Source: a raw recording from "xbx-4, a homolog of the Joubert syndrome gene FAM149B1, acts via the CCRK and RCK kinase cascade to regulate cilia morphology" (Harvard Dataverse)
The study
The authors study XBX-4, the worm homolog of the Joubert syndrome protein FAM149B1, in sensory cilia. The deposit holds live time-lapses of GFP-tagged XBX-4 in AWA, amphid and phasmid cilia, in wild type and dyf-18 mutants (DYF-18 is the CCRK kinase), with kymographs and particle velocities.

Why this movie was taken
It is one of the dyf-18 phasmid recordings, made to compare XBX-4 in the mutant with wild type. All recordings were deposited, including those filed as not moving or discarded, so movement should not be assumed. It shows a live tail in a single plane and one channel (488 nm). Grey is XBX-4::GFP, expressed from the xbx-4 promoter (promoter and tag order inferred from the file name); dendrites and tissue autofluorescence may also appear. There are 347 frames, 0.301 s apart, 0 to 104.1 s; 512 x 512 px, 0.133 µm per pixel (field about 68 µm). No stimulus is recorded; age, immobilisation and orientation are unknown. Light smoothing, fixed contrast with gamma 0.5 (bright spots may clip); no bleach, drift or focus correction was applied for this version.

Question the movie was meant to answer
Where is XBX-4::GFP in the phasmid cilia of a dyf-18 mutant, and does any of it move along them, in which direction and how fast?

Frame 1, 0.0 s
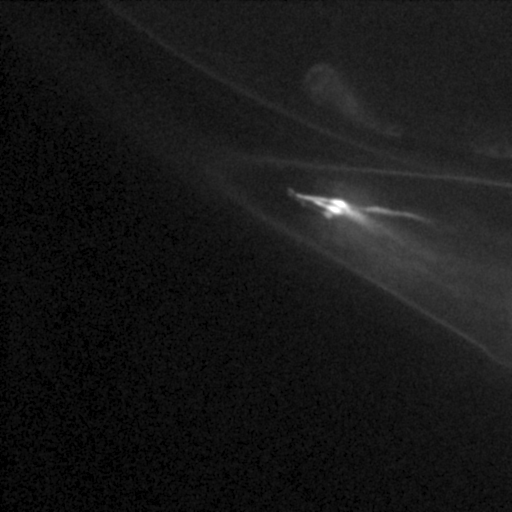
The phasmid is a paired chemosensory organ in the worm's tail. On each side, the PHA and PHB neurons send dendrites rearward, each ending in a single cilium that reaches the outside through a channel made by sheath and socket glia. In wild-type worms, kinesin-II and OSM-3 carry IFT trains from the ciliary base to the tip at about 0.7 µm/s in the middle segment and faster distally, and dynein-2 returns them. Other work shows that DYF-18/CCRK activates the MAK-family kinase DYF-5, that losing either lengthens cilia, and that such kinases modulate IFT [PMC9391949]. This recording asks where XBX-4 goes without DYF-18, and whether it still travels like IFT cargo.

At the start, XBX-4::GFP is most concentrated in two adjacent swellings, probably the PHA and PHB ciliary bases, which clip in this display, so their excess is hard to judge. Two thinner, dimmer processes run from them toward the narrowing tail, converge 3–4 µm away and continue as merged label to about 7 µm, so XBX-4 apparently still enters the mutant cilia. Blurred signal on the body side probably marks dendrites leaving focus; the sharper process there and the faint spot beside the bases remain unassigned, perhaps belonging to another dendrite or the opposite phasmid. One frame cannot show transport.

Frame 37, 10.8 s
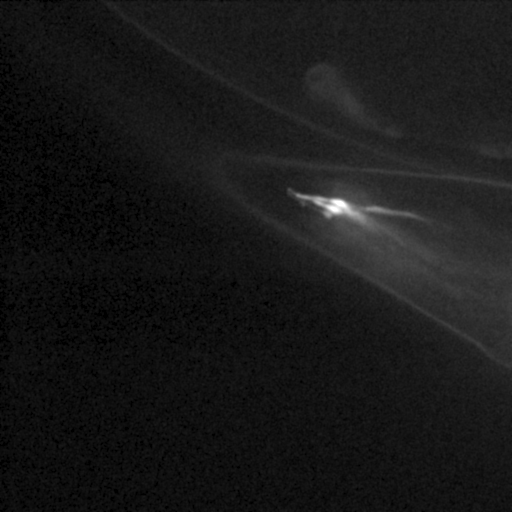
XBX-4::GFP keeps the same overall distribution for these 10.8 s, but part of it is moving toward the tip. The two presumed ciliary bases remain the strongest pools, and both cilia stay labelled to where they converge and beyond. The tail barely shifts, so movement within the cilia is not the animal moving. The faint spot beside the bases and the sharper process on the body side persist in place, so neither is a passing particle.

Beyond the convergence, a stretch roughly 20% brighter than its surroundings travels from about 4 to 6 µm from the base between 1.3 and 7.0 s, at about 0.35 µm/s. Directed transport toward the tip explains this better than focus, which would change a whole region together. It is about half the wild-type middle-segment speed of 0.7 µm/s, so XBX-4 may be riding slowed trains, or a loose group of molecules that keep detaching and rebinding.

Closer in, one cilium ends the interval with a new bright stretch 2–3 µm from its base, so the region just short of the convergence is being refilled while most of the pool stays put.

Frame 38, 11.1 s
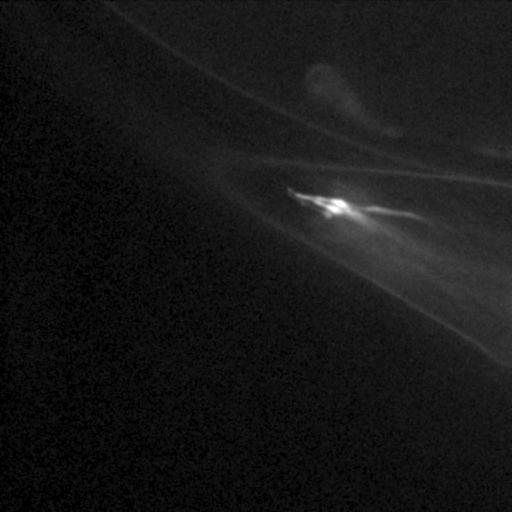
XBX-4::GFP shows no transport step over this 0.3 s, and none would be expected to be visible. The two presumed ciliary bases still hold the strongest pools, both cilia stay labelled through their convergence, and the cilia, the spot and the body-side process hold position to within about 0.03 µm, so tail movement adds almost nothing.

An IFT train at the wild-type middle-segment speed would advance only about 0.2 µm, and XBX-4 at the roughly 0.35 µm/s seen a few seconds earlier about 0.1 µm. Either is smaller than the blur of a patch, so the slight changes in outline near the convergence are noise-level and give no sign of dynein-2-driven return. The distal signal fell to its local average after the earlier patch passed, and the brighter stretch short of the convergence is in place in both frames. Whether XBX-4 moves has to be read over several seconds, because that is how long these slow patches take to cross a resolvable distance.

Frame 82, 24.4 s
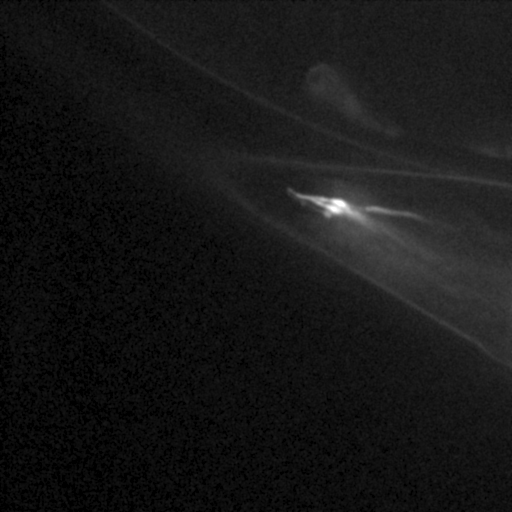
XBX-4::GFP continues to leave for the tip in discrete patches while the overall pattern stays steady for another 13.3 s. The two presumed ciliary bases remain the dominant pools, and both cilia stay labelled without visible lengthening or shortening, to an end about 7 µm from the bases.

The stretch that was bright about 2.5–3 µm from the base at the start of this interval travels through the convergence to about 5 µm by 19.4 s, at about 0.2 µm/s near the base and nearer 0.35 µm/s farther out. A second patch then emerges about 1.5 µm from one base at 19 s and has reached about 2.3 µm by the end. The brighter stretch now nearer its base is therefore a new patch behind an older one, not XBX-4 moving backward.

This is directional movement, slower than the 0.7 µm/s of wild-type middle-segment IFT. Each patch adds only about 10–15% to the local signal, so much of the ciliary XBX-4 may be stationary or evenly spread. The faint spot and the sharper body-side process persist in place, making them unlikely to be IFT particles.

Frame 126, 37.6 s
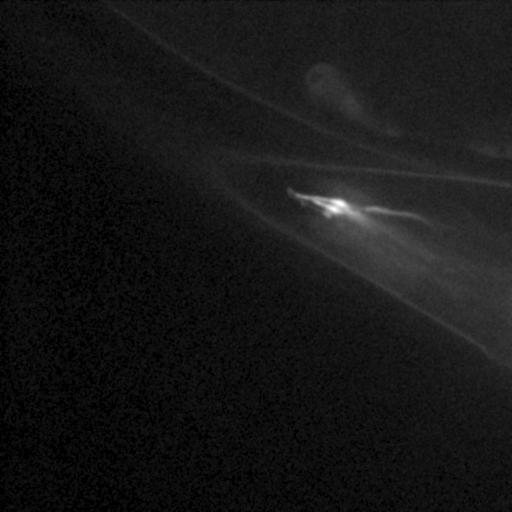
XBX-4::GFP remains mostly in the two presumed ciliary bases, with a smaller pool moving slowly out along a cilium. The patch that emerged in the previous interval advances from about 2.3 µm to 3.7 µm from its base by 31 s, at about 0.19 µm/s, and then fades into the shared signal at the convergence. The smoothing of the stretch about 2 µm from one base is that patch moving on, rather than local exchange in place.

Both bases are about 9% dimmer after these 13.2 s, and less of each clips, while their positions and the end of the merged label stay nearly fixed. The surrounding tissue loses only 1–3% and the blurred halo around the bases does not dim, so bleaching alone explains little of this. A slow focus drift is the simpler cause, spreading the bases' light without removing it. Net loss of XBX-4 from the bases is unlikely, because no matching build-up appears in the cilia or dendrites.

The faint spot and body-side process remain in place, again behaving as fixed structures rather than IFT particles.

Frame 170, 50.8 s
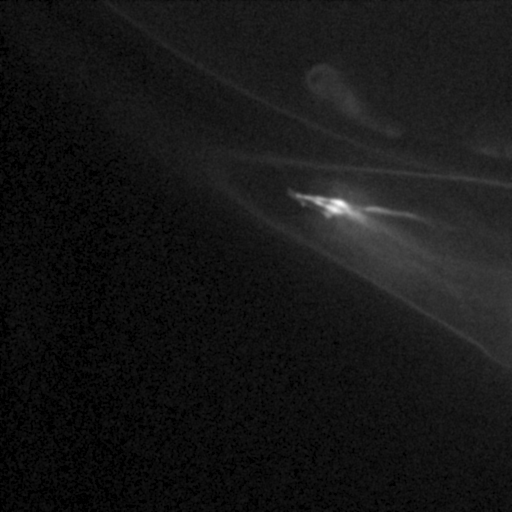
XBX-4::GFP is now moving outward in both cilia. In one, a patch appears about 1.5 µm from the base at 44.5 s and has reached 2.7 µm by 50.8 s, at about 0.2 µm/s. In the other, a patch starts at the same distance near 41 s and creeps to 2.8 µm, at about 0.13 µm/s. The brighter stretches that the two cilia now show just short of the convergence are therefore travelling loads that happen to arrive there together, not XBX-4 held at a fixed site.

These speeds are well below the 0.7 µm/s of wild-type middle-segment IFT. In wild-type phasmid cilia single kinesin-II motors cross the transition zone at about 0.1–0.35 µm/s and speed up beyond it [PMC11043347], so XBX-4 may be moving with motors that stay slow farther out than usual. A cilium tilted out of the image plane would also look slower than it is.

Both bases have dimmed by another 6–8%, again with little change in the tissue or halo, so slow defocus remains likelier than unequal exchange. The cilia remain labelled to the same end point, so the mutant neither empties nor extends them over these 13.2 s.

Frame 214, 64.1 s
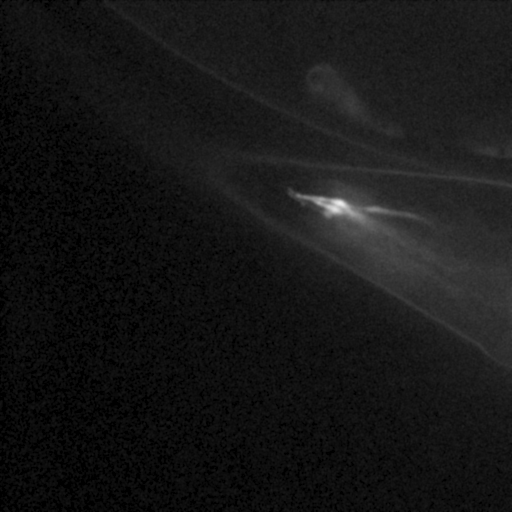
XBX-4::GFP completes a visible journey toward the ciliary tip in this interval. The brightest patch leaves the region just short of the convergence at about 51 s, passes into the shared distal stretch and reaches about 6.5 µm from the base, near the end of the label, by 61.6 s. Its speed rises to about 0.4 µm/s beyond the convergence, from about 0.2 µm/s closer to the base. That matches the order of wild-type IFT, slower proximally and faster distally where OSM-3 works alone, though both values are low. Another patch sets out from about 1.4 µm at 59.5 s and has reached about 2.6 µm by the end.

The brighter stretch that recurs just short of the convergence is therefore a new load each time, and its apparent step toward the base is one patch replacing another. No patch is seen returning.

Both bases are another 11–12% dimmer, while the tissue changes by at most 3% and the halo does not fall. This fits slow defocus better than bleaching of a shared pool. The small spot beside the merged cilia is fainter but still present. The merged label ends at the same place, giving no sign that the cilia lengthen or shorten.

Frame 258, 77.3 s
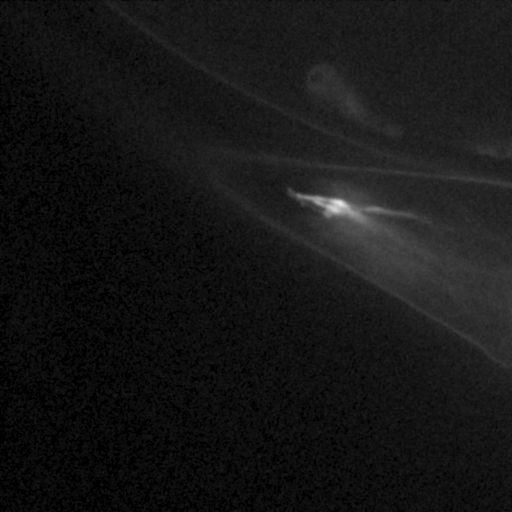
XBX-4::GFP goes on leaving for the tip while its overall distribution holds for these 13.2 s. The patch that set out near 59.5 s reaches about 3.5 µm from its base by 67 s, another crosses from about 3.3 to 5.3 µm between 72 and 78 s at about 0.37 µm/s, and a third emerges at 1.5 µm near 72 s and lies at about 2.8 µm by the end. With several loads spread along the cilium at once, the stretch short of the convergence looks like one smooth, broad band.

All of these displacements are toward the tip. Comparing only the ends of the interval hides this, because a patch has moved on and another has taken its place. None approaches the roughly 9 µm that a 0.7 µm/s train would cover, so this transport is slow, although faster traffic too dim to stand out from the pool remains possible.

The bases are 5–9% dimmer with no build-up elsewhere and a steady halo, in keeping with continuing slight defocus. The small spot beside the merged cilia remains, and the label ends at the same point.

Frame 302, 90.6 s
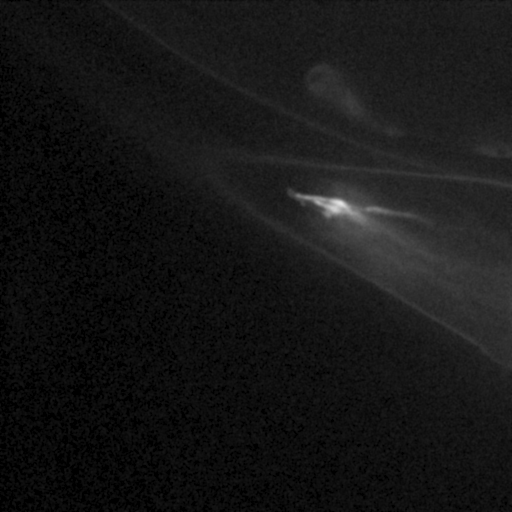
XBX-4::GFP keeps the same standing distribution over these 13.3 s while two more loads move out through it. The patch at about 2.8 µm from the base at the start continues past the convergence and reaches about 5.5 µm by 87.6 s, at about 0.2 µm/s rising to 0.3 µm/s. A following patch becomes distinct at about 2 µm near 83 s and lies close to the convergence, at about 3.4 µm, by the end.

The sharper stretch that has reappeared short of the convergence therefore belongs to this newer procession. It does not need a preferred holding site or a fixed bend to explain it. Successive patches follow one another about 10 s apart here, as expected if the base releases XBX-4, or the trains carrying it, intermittently. No patch returns from the tip.

The two presumed ciliary bases still dominate and are only about 2% dimmer than at 77.3 s. Both mutant cilia remain labelled, and the merged label ends at the same place. The moving part is thus a small fraction laid over a pool whose exchange cannot be seen here.

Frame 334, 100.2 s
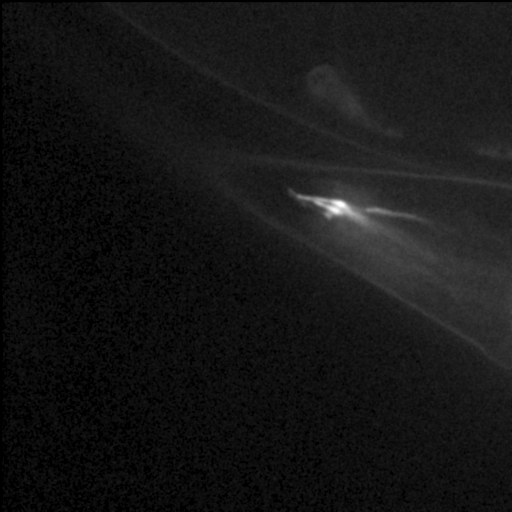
XBX-4::GFP keeps moving outward for most of this interval, before the phasmid abruptly comes into better focus at its end. The patch near the convergence at 90.6 s runs out to about 6 µm from the base by 97.4 s at about 0.4 µm/s, and another appears at 1.4 µm near 95 s and has reached almost 3 µm by 99.9 s. The stretch 2–2.5 µm from one base has smoothed out because its load has moved on toward the tip.

The two presumed ciliary bases continue to dim, by another 8–9%, until 99.9 s, then brighten by 40–50% in the next 0.3 s. New protein could not reach both bases together so quickly, and the neighbouring spot, the body-side process and the dendrites brighten in the same instant. A change of depth has brought more of an existing pool into the plane, either because the tail moved or because the microscope was refocused. The sideways step of about 0.15–0.2 µm at that moment is an image realignment, since the whole field moves and a blank strip opens along its border.

The merged label still ends at the same place, and the clearer gap between the cilia follows from the sharper focus.

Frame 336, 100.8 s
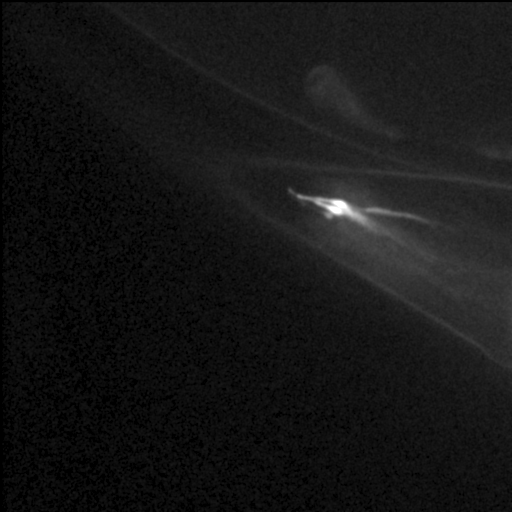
The phasmid is still coming into focus, bringing more of an existing XBX-4::GFP pool into view. Within 0.6 s both presumed ciliary bases brighten enough to clip broadly, while the dendrites leaving them sharpen and can be followed farther toward the body. Transport into the bases should deplete a source, but the dendrites brighten too and neither cilium empties. Meanwhile the blurred halo dims and the tail's edge and the tissue deeper or shallower in the animal soften, as expected if a different depth is now in focus. Whether the tail moved in depth or the focus was adjusted cannot be told.

The bases and near dendrites are now brighter than at the start of the recording, so their long decline was largely defocus and cannot be used to judge turnover. True bleaching is probably no more than the roughly 10% lost by tissue that did not recover. The streaks continuing from the bases strengthen their assignment as PHA and PHB dendrites.

XBX-4 moving at the 0.2–0.4 µm/s of the earlier patches would advance only about 0.1–0.25 µm here, too little to follow while focus is changing. The merged label ends at the same place.

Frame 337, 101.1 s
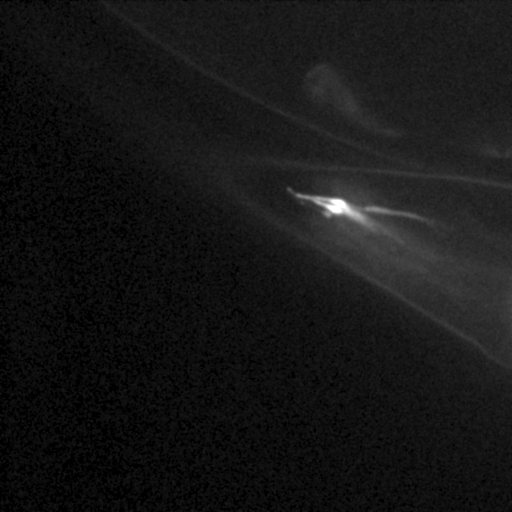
The phasmid cilia do not move within the tail over this 0.3 s; the focus change is simply finishing. Both bases stay clipped and brighten slightly, the near dendrites stay sharp and both cilia stay labelled, so no transfer of XBX-4 between compartments is evident. The body edge has softened, which supports a new depth of focus.

The presumed bases, the body-side process and the end of the merged label all step by about 0.13 µm in each image direction, roughly 0.19 µm in all. This undoes the step of 100.2 s, and the blank strip that had opened along the border of the field closes at the same time. It is therefore an alignment correction applied to the image, not a muscle contraction or XBX-4 travelling. Compared with 99.9 s, the cilia end up only about 0.1 µm nearer the body, a small residual displacement that came with the refocusing.

The step could be mistaken for movement along the cilia in an uncorrected kymograph, but it lasts one frame and displaces everything together. The earlier XBX-4 patches advanced over many seconds past fixed landmarks, so it cannot explain them.

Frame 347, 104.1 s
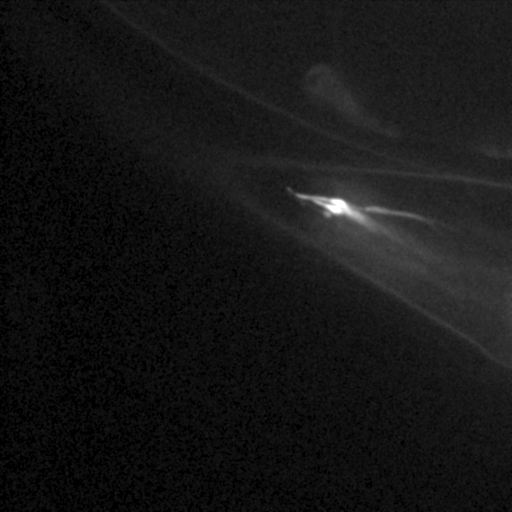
The phasmid stays in its new focus, and XBX-4::GFP stays in the same compartments for these last 3 s. Both presumed ciliary bases, the neighbouring spot and the end of the merged label hold position to within about 0.1 µm.

Within the shared distal stretch, XBX-4 brightens by roughly 20–35% at 4.6–5 µm from the base during the final 1.5–2 s, while the label about 1 µm farther out does not. This is probably another load arriving beyond the convergence, like the patches before the refocusing, but it is too brief to give a speed. Nearer the bases both cilia stay smoothly labelled, with a clear gap between them. A train at 0.7 µm/s would advance about 2 µm here, and none that bright is seen in either direction.

Without DYF-18, XBX-4 therefore still reaches and occupies these cilia, with most of the visible pool at their bases, and part of it travels slowly toward the tip. Most of the pool is not seen to move, which could mean retention or evenly balanced exchange. Return traffic was not seen, though dim retrograde movement could be hidden.

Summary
PHA and PHB each extend a sensory cilium through a glial channel in the tail. Cargo enters at the ciliary base, and in wild type IFT motors carry trains to the tip and back. In this dyf-18 mutant, XBX-4::GFP is strongest from 0 to 104.1 s in two swellings, probably the ciliary bases. Dimmer label fills both cilia, which converge 3–4 µm away and continue to about 7 µm with a stable end point. Over this standing pool, patches about 10–20% brighter than their surroundings leave the bases every 10–25 s and move slowly toward the tip. The clearest travels from 1.5 to 6.5 µm between 44.5 and 61.6 s.

The bases dimmed gradually from about 25 s to 99.9 s, by more than a third, while most tissue lost about 10%. They then rebounded past their starting brightness within about 1 s (100.2–101.1 s) as the dendrites sharpened and tissue at other depths softened. Slow defocus and a return to focus explain this better than XBX-4 leaving and returning, or bleaching. The sideways steps at 100.2 and 101.1 s are opposite image realignments, with a blank border present only between them, and are not tail movement.

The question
The movie answers location well: XBX-4::GFP occupies both mutant cilia and is most concentrated at their presumed bases, with some in the dendrites. Losing DYF-18 therefore does not exclude it from cilia, though whether its amount or distribution is abnormal needs wild type.

Some of it also moves, from base to tip. Eight tracks within 3.5 µm of the base ran at about 0.2 µm/s (0.13–0.28), and six segments beyond ran at 0.3–0.4 µm/s. The body-side process shows no such tracks, and the signal exceeds a control with the timing scrambled. No return movement was detected. Fast trains (about 0.8 µm/s) recurring every few seconds at 10–15% above the pool should have stood out and did not; dimmer or rarer ones could be missed. One wild-type recording also shows base-to-tip streaks, but its alignment jumps made their speeds unreliable, so whether the mutant is slower stays open. Most of the pool is not seen to move, consistent with retention or balanced exchange.

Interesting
1. XBX-4 patches seem to speed up near the convergence, from about 0.2 to 0.35–0.4 µm/s. In wild-type phasmid cilia kinesin-II crosses the transition zone at 0.1–0.35 µm/s and is faster beyond it [PMC11043347]; a slow zone reaching 3 µm out could reflect altered motor handover without DYF-18, or a cilium tilted out of the plane. The movement is well supported, its cause uncertain. Two-colour imaging with kinesin-II, OSM-3 and an IFT protein in mutant and wild type would separate these.

2. The merged label ends in a small kink or spot in the noted frames. It could be XBX-4 held at a tip, or a curled distal segment, since CCRK and RCK kinases also regulate axonemal microtubule stability [PMC9391949]. The kink is fairly clear, its cause uncertain. Compare wild type and rescued animals with a membrane marker, then electron microscopy.

3. A faint spot beside the bases and a separate body-side process persist throughout. They could belong to the opposite phasmid or another ciliated neuron such as PQR, or the spot could be shed material in glia. Persistence is clear, identity unknown. Dye filling may fail in this mutant, so use cell-specific neuronal and glial reporters in z-stacks.

